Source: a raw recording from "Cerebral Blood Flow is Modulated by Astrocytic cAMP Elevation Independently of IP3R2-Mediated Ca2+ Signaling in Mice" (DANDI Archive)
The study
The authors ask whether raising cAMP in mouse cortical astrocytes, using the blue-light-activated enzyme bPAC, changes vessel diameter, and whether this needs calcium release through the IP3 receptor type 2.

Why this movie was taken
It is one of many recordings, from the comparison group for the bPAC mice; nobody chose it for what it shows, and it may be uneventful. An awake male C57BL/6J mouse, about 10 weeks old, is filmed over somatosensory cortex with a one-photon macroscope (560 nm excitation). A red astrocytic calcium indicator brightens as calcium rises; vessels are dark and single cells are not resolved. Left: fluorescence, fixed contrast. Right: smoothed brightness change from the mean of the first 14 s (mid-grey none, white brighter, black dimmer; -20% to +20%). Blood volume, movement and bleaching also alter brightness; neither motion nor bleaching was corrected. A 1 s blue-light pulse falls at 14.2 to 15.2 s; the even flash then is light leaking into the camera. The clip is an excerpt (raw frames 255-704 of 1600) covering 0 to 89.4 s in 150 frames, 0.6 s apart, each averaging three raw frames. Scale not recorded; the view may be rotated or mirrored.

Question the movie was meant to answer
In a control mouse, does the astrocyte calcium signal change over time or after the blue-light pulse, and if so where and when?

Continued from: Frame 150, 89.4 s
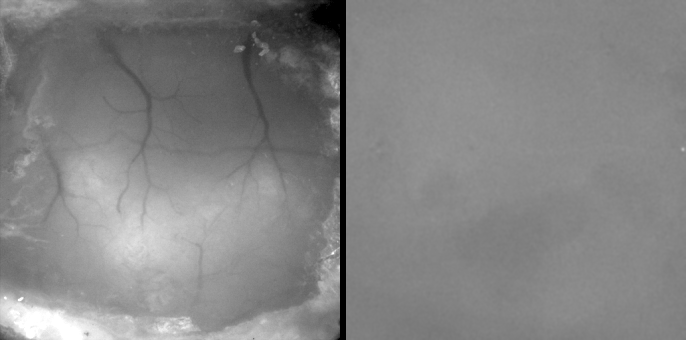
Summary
Astrocytes tile the cortex, contacting synapses and vessels. In other work, their calcium follows changes in arousal through noradrenaline (PMC10089924), with release largely through IP3 receptor type 2 (PMC12293227). Here the pooled signal opened about 9% above its pre-pulse average, fell to average by 3.6 s and to about 4% below by 11 to 12 s, and was already turning up again before the light. The flash at 14.4 and 15.0 s was leaked light. A brief rise peaked near 17 s, and others followed near 42 s (about equally large), 64 s and 87 s. Each built and reversed within seconds, as calcium release followed by pump clearance would, although calcium was not separated from other causes. Between rises the cortex returned to much the same low level (about 12, 27, 52 and 75 s), probably near rest, sinking 1 to 2% overall. That loss was greatest in the brightest, lower cortex, as bleaching would produce. Surface vessels darkened during several of the falls and lightened at some onsets and small lifts, so blood probably shares in the faster changes, but no vessel clearly changed calibre.

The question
The movie answers partly. The signal clearly changes over time: it is high at 0.0 s, low by 12 s, and rises widely near 17, 42, 64 and 87 s, most strongly beside the large branching vessel on the ring's side, with a smaller patch opposite. A rise did follow the pulse (15.6 to about 21 s), but one pulse cannot settle its cause. A similar rise came without light (41.4 s), and the signal was already recovering at 13.2 to 13.8 s. Other recordings help a little. After the same 1 s pulse, another awake recording of this mouse peaked near 17 s and a second control mouse near 20 s, but a third, which had peaked about 5 s before the pulse, did not respond. The late peaks and the missing response argue against simple brightening of the indicator by blue light, which some red indicators show (PMC3586699). Light-evoked arousal, a direct effect on the tissue and coincidence remain possible. There is no evidence of a lasting light response. Calcium is the likeliest source of the fast rises, but blood volume, movement and bleaching contribute to an unknown degree.

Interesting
1. The rises recur every 23 to 25 s here, but another recording of the same mouse peaked near 17, 34 and 71 s, so a fixed rhythm is unlikely. Irregular arousal, or a recovery period of astrocyte stores, could space them. A small shift of the cortex preceded the rise near 42 s and marked the start of the one near 64 s. I am fairly sure of the repetition. Test: longer light-free recordings with pupil, locomotion and a noradrenaline sensor.

2. The smaller patch opposite trails the upper cortex by roughly half a second or less, and its peak comes about a second later near 17 and 42 s but not near 64 and 87 s. These astrocytes may release calcium later or clear it more slowly, or local blood may differ. Confidence is moderate to low. Test: motion-corrected regional traces at full frame rate and two-photon imaging of both areas.

3. Large vessels gain about 5 to 10% of their contrast during several falls, most clearly near 2 and 44 s, but not consistently in the later low phases. Blood may fill the cortex as each calcium rise ends, without showing that astrocytes cause it. Confidence is moderate for the vessel change and low for its link to calcium. Test: simultaneous reflectance imaging, a calcium-insensitive red control, and the same recording in mice lacking IP3 receptor type 2.

